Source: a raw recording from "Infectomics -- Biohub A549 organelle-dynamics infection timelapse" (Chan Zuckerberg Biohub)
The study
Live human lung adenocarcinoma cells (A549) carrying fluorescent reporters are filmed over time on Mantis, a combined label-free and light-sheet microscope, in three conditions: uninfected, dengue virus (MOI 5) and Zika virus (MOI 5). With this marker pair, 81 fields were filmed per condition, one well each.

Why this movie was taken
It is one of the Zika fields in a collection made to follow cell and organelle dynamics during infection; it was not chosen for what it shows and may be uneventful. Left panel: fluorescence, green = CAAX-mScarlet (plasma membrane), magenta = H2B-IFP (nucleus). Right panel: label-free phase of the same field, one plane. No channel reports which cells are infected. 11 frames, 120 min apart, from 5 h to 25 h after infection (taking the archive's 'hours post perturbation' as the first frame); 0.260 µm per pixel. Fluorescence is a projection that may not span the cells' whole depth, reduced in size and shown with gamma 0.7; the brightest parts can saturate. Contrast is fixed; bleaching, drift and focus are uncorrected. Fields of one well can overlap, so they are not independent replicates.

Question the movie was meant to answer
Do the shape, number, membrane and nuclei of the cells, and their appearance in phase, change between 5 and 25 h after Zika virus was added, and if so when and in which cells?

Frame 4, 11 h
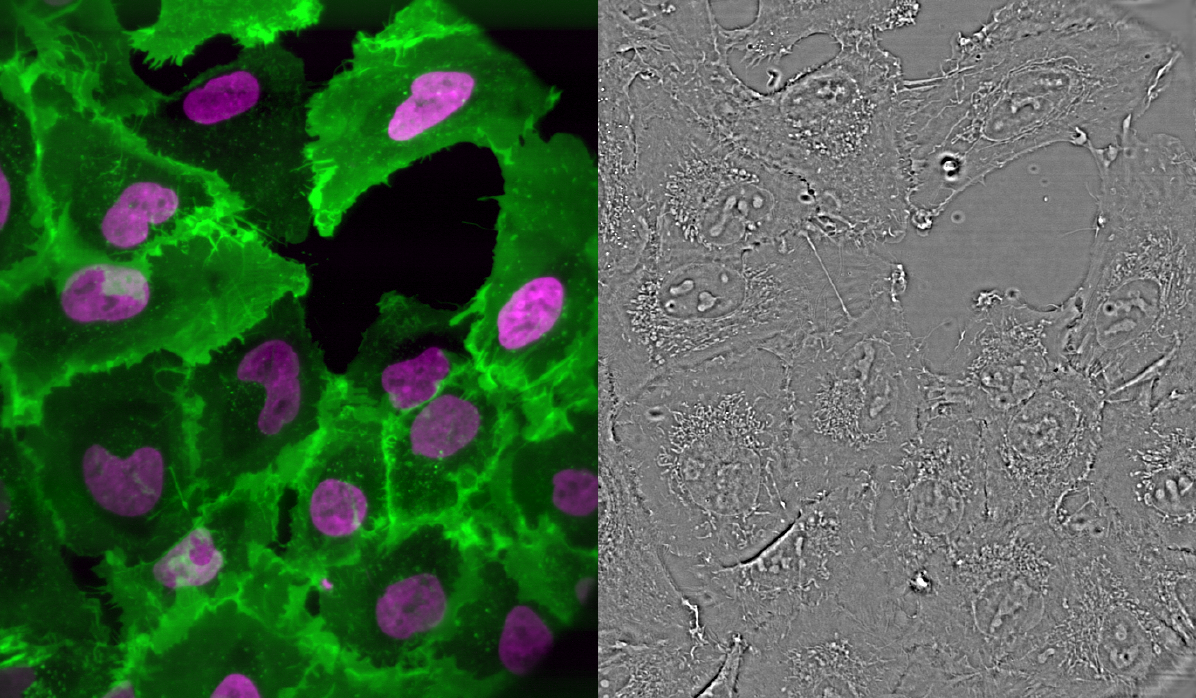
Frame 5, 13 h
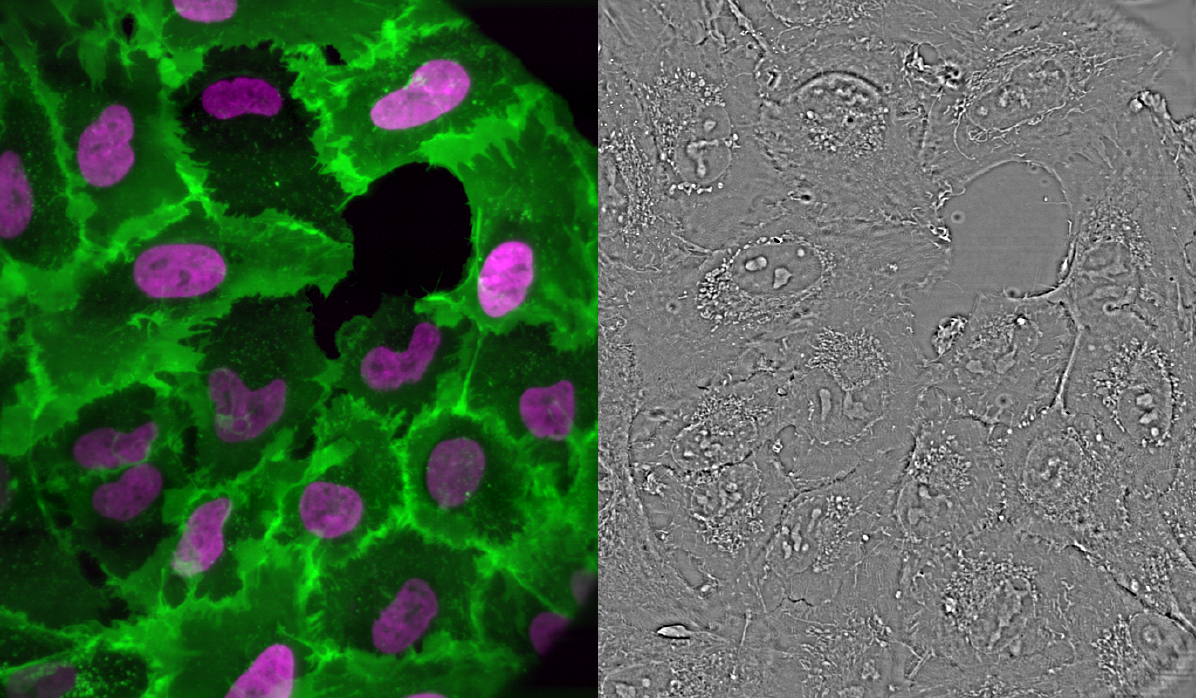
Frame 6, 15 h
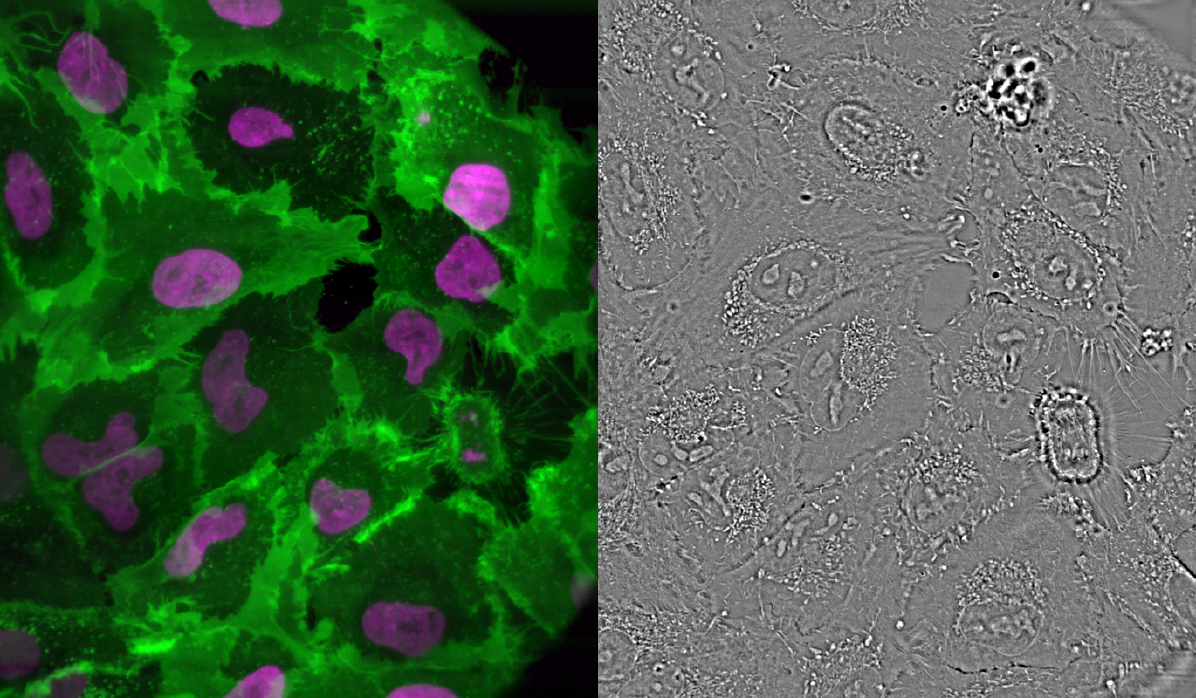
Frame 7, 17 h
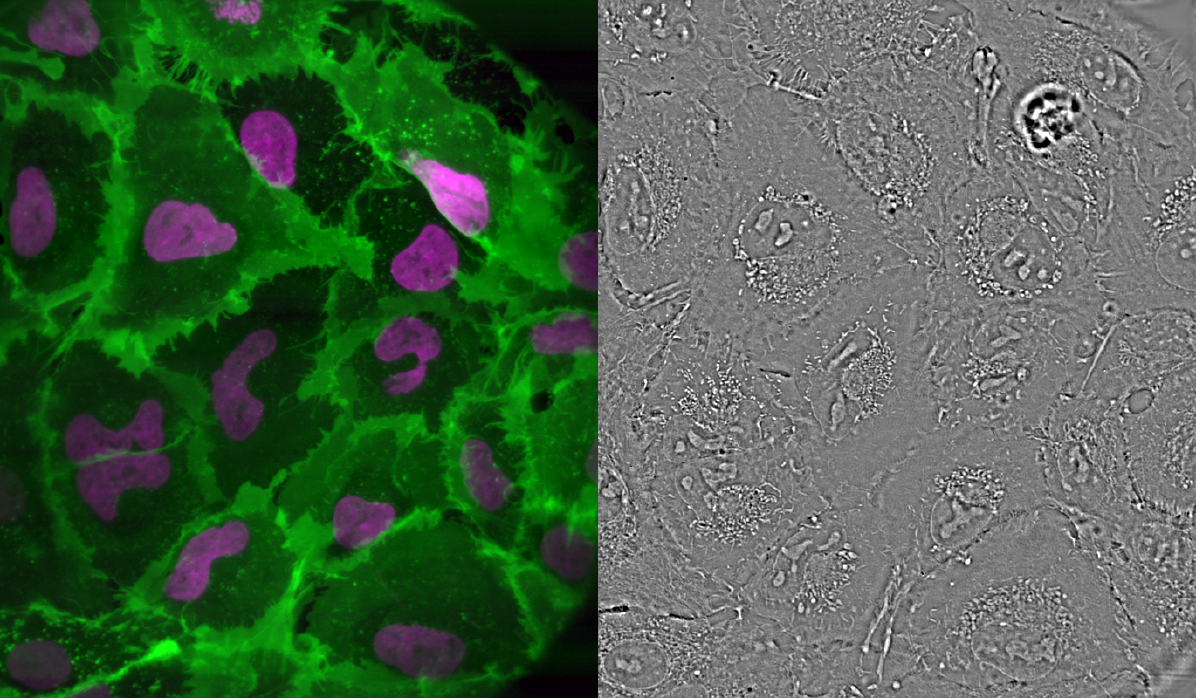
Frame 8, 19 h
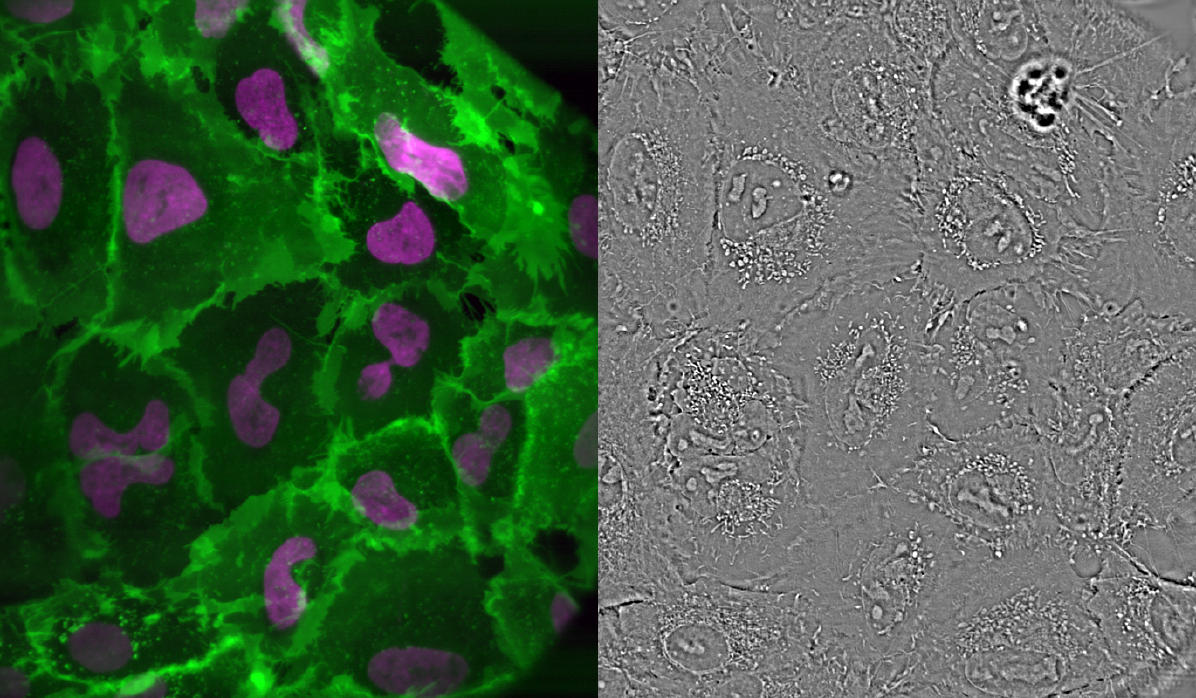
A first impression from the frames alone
Both sister nuclei slowly constrict into dumbbells, without mitosis. Both nuclei pass from indented (11 h) to V-shaped (13 h). The right one then becomes tailed (15 h), hooked (17 h) and two unequal lobes on a thin neck (19-25 h). The left one follows from crescent to narrow-waisted dumbbell by 21-25 h. H2B never condenses, the cells never round up, and the lobes neither rejoin nor clearly separate over several frames. The same slow course in both sisters, with a lag, suggests a shared cause: an inherited envelope or lamina defect, a cytoskeletal ring around the neck, or a growing juxtanuclear compartment. Perinuclear flavivirus replication sites are one candidate, but no channel marks infection.

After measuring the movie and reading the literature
Two nuclei narrow into dumbbells without dividing
In one Zika-exposed field, two neighbouring nuclei that are probably sisters slowly change from round to two-lobed with a thin neck and no visible division, but the cause is untested and lobed nuclei also occur in uninfected cells of this cancer line.

The tests that would decide cause could not be run: there is no infection marker, no lamin or cytoskeletal channel, no 3D stack, and one well per condition. The one mechanism test I could run, phase texture in the nuclear bay, did not separate Zika from uninfected or dengue cells.

What is seen is narrower than the title. Two of the two nuclei named go from small and round or oval at 9 h to two lobes with a thin neck. The left is indented at 11 h, V-shaped at 13 h, a crescent at 15-17 h and a dumbbell by 21 h, its neck narrowing from 6.5 to about 3 µm. The right is bent, tailed and hooked, then splits unequally, with a neck of about 1.4-2.4 µm from 17 h. No condensation appears at any sample, although a neighbour's anaphase is plain in the same channel at 15 h.

Could the projection have made it? The overall bending, over several frames in focus, is hard to make that way. But the projection may omit depth, and the left nucleus doubles in area and gains half its H2B signal from 9 to 11 h, so a hidden second nucleus is not excluded. Neck continuity at 23-25 h and display-gamma effects on a five-pixel neck are also open. Sisterhood is inferred: three small nuclei meet at 9 h. I first took a third nucleus as a repeat, but its two near-equal bodies, after a mitosis at 15 h, may be a binucleate cell. It is not counted.

A grainy organelle cluster lies in both bays early on, which makes a juxtanuclear compartment the most likely agent, but its texture excess has gone by 23-25 h in the left nucleus. Objects of low solidity rise from 1 of 13 to 9 of 18 in this field, of which 3 are debris or overlap, and from 0 of 13 to 3 of 14 in another Zika field. Uninfected fields go from 3 of 43 to 10 of 58, and dengue from 2 of 10 to 3 of 12. By my reading dengue matches Zika at 25 h, and lobed nuclei stand in uninfected cells throughout, one with four lobes. No thin neck was seen forming in 0 of 5 other movies examined by eye, too few to call it Zika-specific.

The nearest paper opened, PMC13288479, reports one-sided juxtanuclear Zika vesicle clusters in A549 cells; its word search found no nuclear indentation. What remains new is the time course of two nuclei. Ordinary A549 lobulation after an irregular division remains a strong rival.

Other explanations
(1) Spontaneous A549 lobulation, including missegregation, multipolar or failed division: about 35%. For: a four-lobed nucleus lasts all movie in uninfected other8, lobed nuclei at 5 h in other7 and dengue, heart-shaped nuclei in other6; three small nuclei meet at 9 h. Against: no round-to-thin-neck course found by eye in 3 uninfected fields. (2) Lamina or envelope defect inherited by sisters: about 10%. For: 2 of 2 presumed sisters. Against: other nuclei in the field are also indented, relation unknown; sisterhood unproven; no lamin channel. (3) Cytoskeletal ring at the neck: about 10%; no actin, vimentin or tubulin channel, so untested; no CAAX band. (4) Two overlapping nuclei in projection: about 10% for Left (area and H2B jump 9 to 11 h), about 5% for Right; smooth bent outlines through intermediate shapes speak against; a 3D stack is needed. (5) Early apoptosis: under 5%. (6) Purely an imaging artefact: about 2%. These can act together and are not meant to sum to 100%.

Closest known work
Nearest opened: PMC13288479 (word search; abstract read): Zika replication vesicles cluster on one side of the nucleus in A549 cells, with aggresomes. Same: virus, cell line, juxtanuclear position. Differs: no match for indent, deform, lobed, kidney or nuclear shape. PMC10754076 (opened, a check, word search; abstract): live imaging of perinuclear flavivirus replication compartments; no match for deform, kidney, concave or indentation, in a held text of 37,239 characters. PMC10766649 (opened): SUN2 and flavivirus cytoskeletal rearrangement; matches shown do not concern nuclear shape. PMC7381349 (opened): Zika alters PML bodies and mitochondria; passages shown do not report lobing. Word searches cannot exclude figures that show it. Not opened, abstracts only: PMC5303270, Zika gives extra centriolar foci and spindle misplacement; PMC9377710, bilobed nuclei from nuclear F-actin opposed by lamin A; PMC516025, cytoskeleton and lobulation in HL-60. From memory, not retrieved: Zika cytoskeletal-cage work described bent nuclei beside the factory; a lead only. Left as new: only the time course of 2 nuclei from round to thin-necked after division.

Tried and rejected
Third nucleus as a repeat: withdrawn, binucleation not excluded. Lower C-shaped nucleus: track jumps at 19-23 h, not used. Solidity as a condition test: rejected, touching nuclei and debris count. Phase texture as viral signature: rejected, similar in uninfected and dengue. Saturation: none in these nuclei at 11-19 h, raw maximum 106-169. Mitosis at a sampled frame: not seen, whereas the neighbour's anaphase at 15 h is detected in the same channel; a mitosis completed within 2 h is unlikely given continuous shapes but not excluded. Not run: all 81 fields per condition, time since mitosis in controls, 3D continuity, infection, lamin and cytoskeleton stains.

